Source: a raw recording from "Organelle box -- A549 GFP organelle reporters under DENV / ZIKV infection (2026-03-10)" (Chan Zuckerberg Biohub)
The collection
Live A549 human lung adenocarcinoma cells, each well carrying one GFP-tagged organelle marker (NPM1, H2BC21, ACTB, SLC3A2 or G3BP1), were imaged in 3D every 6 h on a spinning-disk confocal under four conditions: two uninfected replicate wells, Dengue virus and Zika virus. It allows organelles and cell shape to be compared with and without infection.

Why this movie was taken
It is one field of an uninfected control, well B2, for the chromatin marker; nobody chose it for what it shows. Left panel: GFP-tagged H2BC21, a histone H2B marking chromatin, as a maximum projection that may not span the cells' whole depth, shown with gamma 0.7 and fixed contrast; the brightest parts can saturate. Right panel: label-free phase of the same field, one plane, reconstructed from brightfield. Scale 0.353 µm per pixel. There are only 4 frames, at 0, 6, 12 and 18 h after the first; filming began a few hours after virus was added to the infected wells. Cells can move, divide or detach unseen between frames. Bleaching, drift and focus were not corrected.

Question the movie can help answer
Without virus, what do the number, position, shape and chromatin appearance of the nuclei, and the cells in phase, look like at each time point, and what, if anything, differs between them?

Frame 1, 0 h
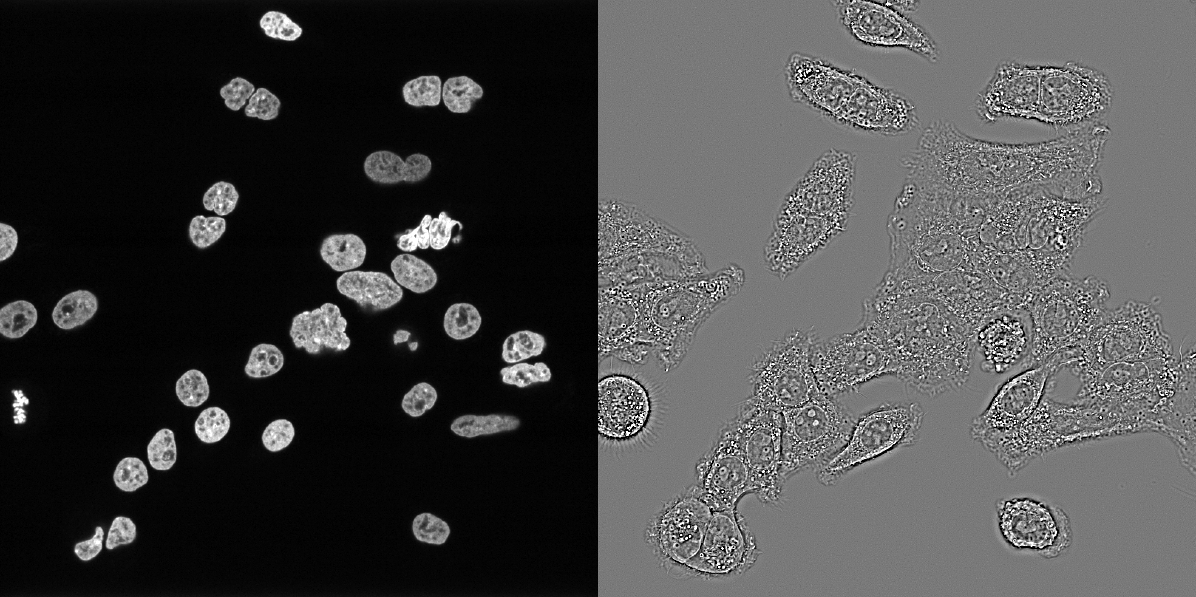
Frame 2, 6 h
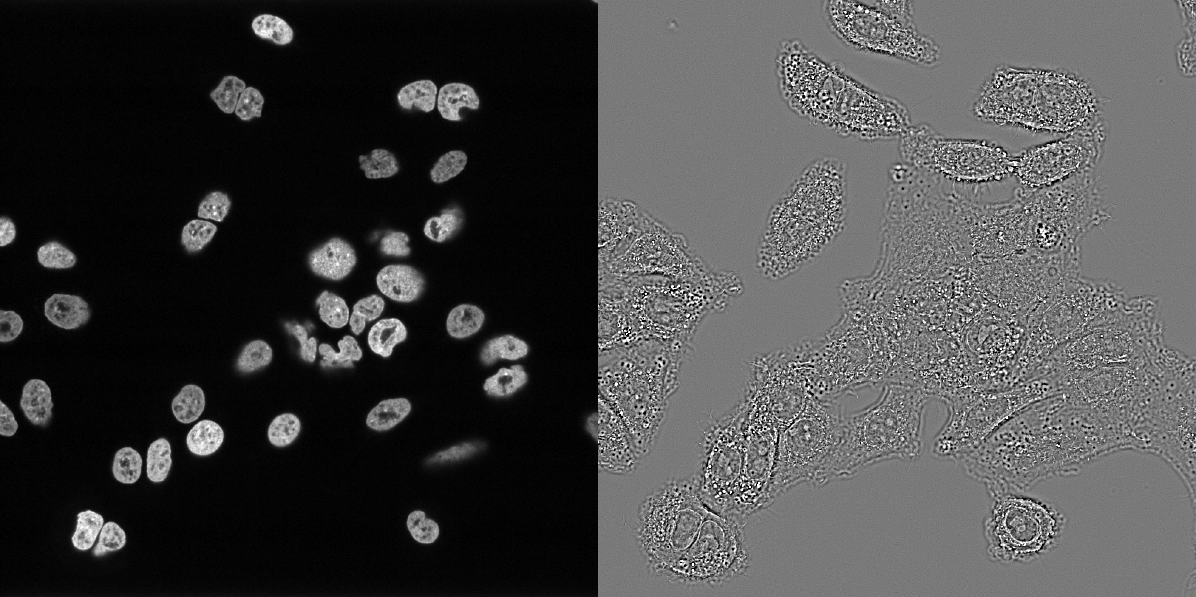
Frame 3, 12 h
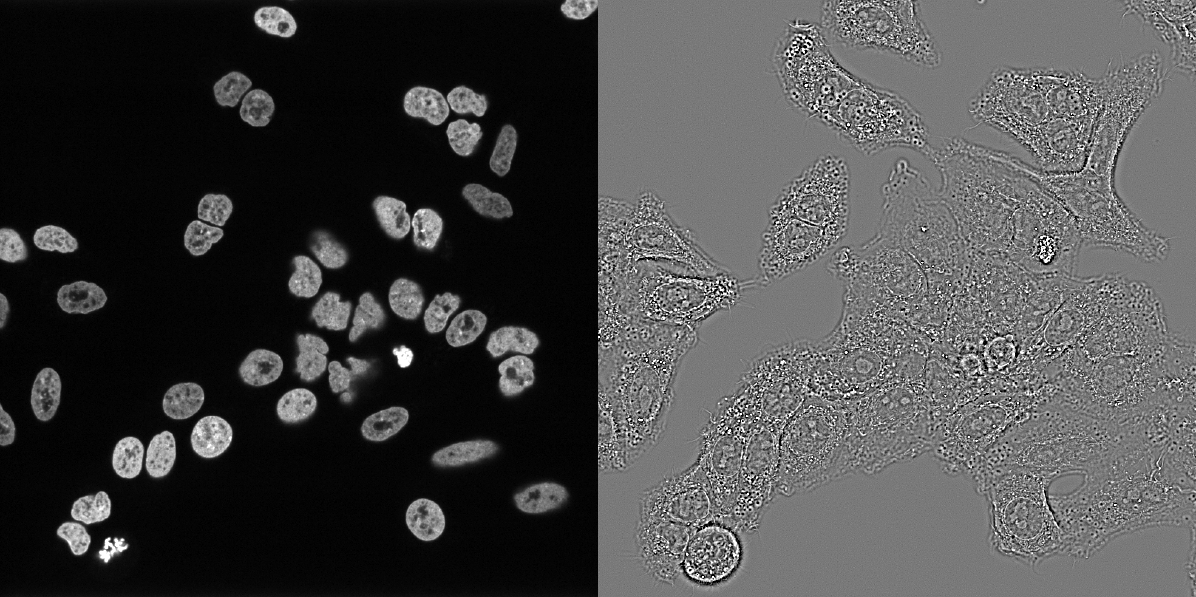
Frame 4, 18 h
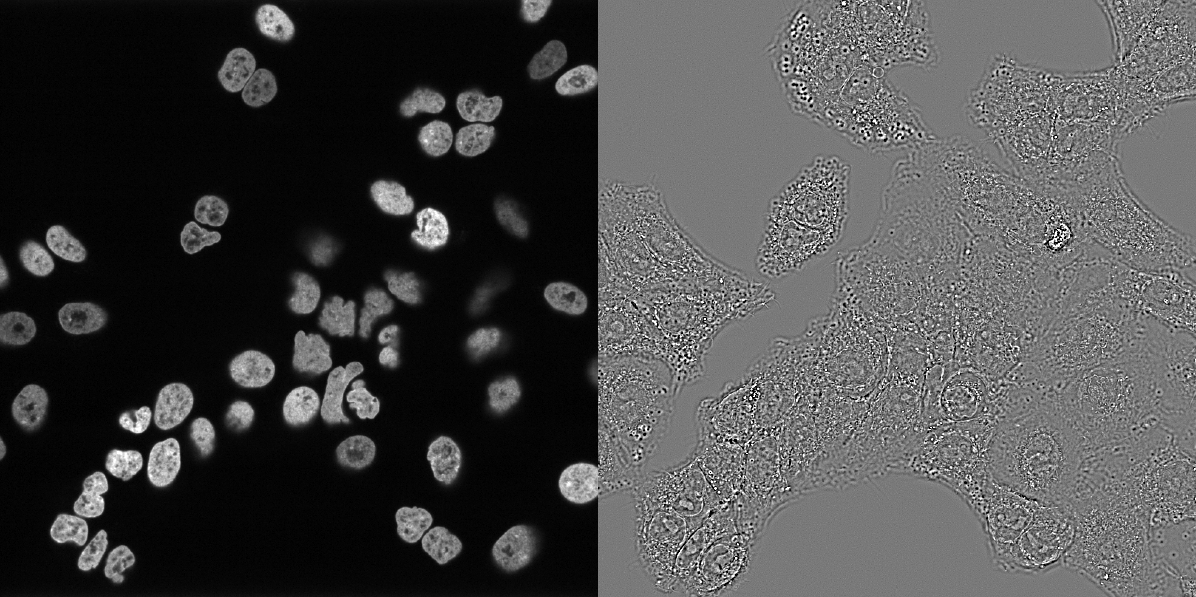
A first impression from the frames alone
Possible cell-in-cell figure in an uninfected sheet. Seen: a long nucleus curves along one side of a round body with a distinct phase rim, and that body contains a lobed nucleus with open chromatin. Known: a crescent host nucleus around an enclosed cell is typical of entosis. Inference: one cell may have been internalised while alive, because its chromatin is not condensed. A round cell on top or wedged between neighbours would look the same in one phase plane.

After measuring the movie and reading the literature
Possible living cell inside another, uninfected lung-cancer sheet
In one place, at one time point, in an uninfected sheet of lung-cancer cells, a round body containing a nucleus with uncondensed chromatin lies in the hollow of a neighbour's bent nucleus, as when one living cell enters another, but without depth or membrane images a cell merely wedged against or lying over its neighbour would look the same.

The tests that would decide this could not be run: there are no z-slices, no membrane label and no frames closer than 6 h. What follows rests on one figure in one frame.

Carcinoma cells growing as a sheet sometimes take in a living neighbour: the inner cell is round and the outer nucleus is pushed into a crescent. The first reader saw such a figure in an uninfected A549 field at 18 h. The figure is there; enclosure is not shown.

Seen. A round body about 18 µm across has a phase rim that can be followed all the way round. None of 100 random places in that frame matched it, narrowly, and none of 33 other nuclei in that frame did. Across eight uninfected frames, however, 17 of 215 nuclei equalled its mean strength and 4 of 215 equalled both scores; the ten strongest were mitotic cells or cells with a bold edge, not rings within a flat sheet. So the rim's strength is unusual for this sheet, not for the dataset. Against the reading, a fixed-circle test finds only half of the rim above background, the better half lying beside the bent nucleus and at the top. That nucleus is smoothly concave towards the rim, though its arc is flatter than the rim and it may be two nuclei. The enclosed nucleus is lobed, of ordinary size and H2B signal and unsaturated, unlike a pyknotic body nearby at 12 h. It is not visibly apoptotic; that it is alive is inferred.

Recurrence. Of the 24 largest nuclear pockets among 675 objects in six movies, only this one held a round body. One case gives no frequency and no comparison with infection.

Interpretation. A rounded cell wedged beside, above or below its neighbour (about 45%) and early live cell-in-cell (about 40%) are not separable. The maximum projection of GFP can set nuclei at different heights side by side, and a single phase plane can draw a full rim around a cell that nothing encloses, so the excerpting of the 3D data could itself have produced the appearance. Nuclei nearby were already deformed at 6 and 12 h. A rounded daughter cell is possible (about 10%); a dying engulfed cell is unlikely.

Literature. The nearest paper opened, PMC5624876, shows entosis at 1.5-2% in untreated adherent A431 and MCF7, with enclosure proven and a first stage with diffuse chromatin and no separate lumen. Mitosis-linked entosis is known in MCF7 and HCT116, and spontaneous entosis in BxPC3. I found no A549 report in open titles and abstracts. If confirmed, only the cell line would be new. The archive's 3D phase and predicted membrane channels are the next test.

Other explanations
(1) Rounded cell wedged beside, above or below its neighbour, not enclosed, about 45%. For: crowded sheet with nuclei lobed already at 6 and 12 h; the strongest rim adjoins the bent nucleus's own edge, so part of it may be that nuclear boundary; one plane cannot separate the cases. Against: the contour also continues where there is no bent nucleus, and no other round rim in the sheet was found at comparable strength in frame 4 (0 of 33 nuclei). (2) Recently divided daughter still rounded, about 10%. For: free rounded sisters with lobed open nuclei occur (other4 frame 1); PMC5505699 shows a daughter engulfed. Against: no sister identified; division would be unseen. (3) Engulfed dying cell or late entosis, about 4%. For: dying cells nearby at 0 h and 12 h. Against: chromatin neither condensed nor saturated. (4) Display or texture artefact, about 1%: see; the nuclear arc comes from a different channel.

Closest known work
Nearest: PMC5624876 (opened, passages): entosis in adherent untreated A431 and MCF7 at 1.5-2%, crescent outer nucleus, rounded inner cell, five stages, enclosure proven by correlative SEM and time-lapse. Same: adherent carcinoma sheet, bent nucleus, diffuse inner chromatin. Differs: other lines; enclosure unproven here. What is left as new is only the cell line, if enclosure were shown. PMC5505699 (opened, passages): mitosis-linked entosis, constitutive in MCF7 and HCT116, induced in 16HBE by Cdc42 depletion; no division link seen here. PMC7563411 (opened, passages): spontaneous entosis in adherent BxPC3, five figures in a field of about 100 cells, most cell-in-cells without degeneration. PMC9102690 (opened for A549/lung): lung adenocarcinoma prognosis only. PMC6002405 and PMC12523579: opened by term search, no A549. No A549 entosis report found (titles and abstracts of open papers only).

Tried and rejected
A generic ring detector ranks free mitotic and rounded cells first; the target scores 15.0 against 58.8 for the best and is outside the top 30, so it gives no frequency. A contour search allowing small radii locked onto the nuclear outline and was discarded. The first concavity fit failed in segmentation and was replaced. The random-place control was too easy, so a nucleus-centred one was added; it weakened the claim that the rim strength is exceptional across movies. Its free-edge filter failed to separate cells (214 of 215 passed), so the top ten were viewed instead. Linking the body to the dying cells at 0 h or 12 h was not adopted because 6 h gaps prevent tracking.

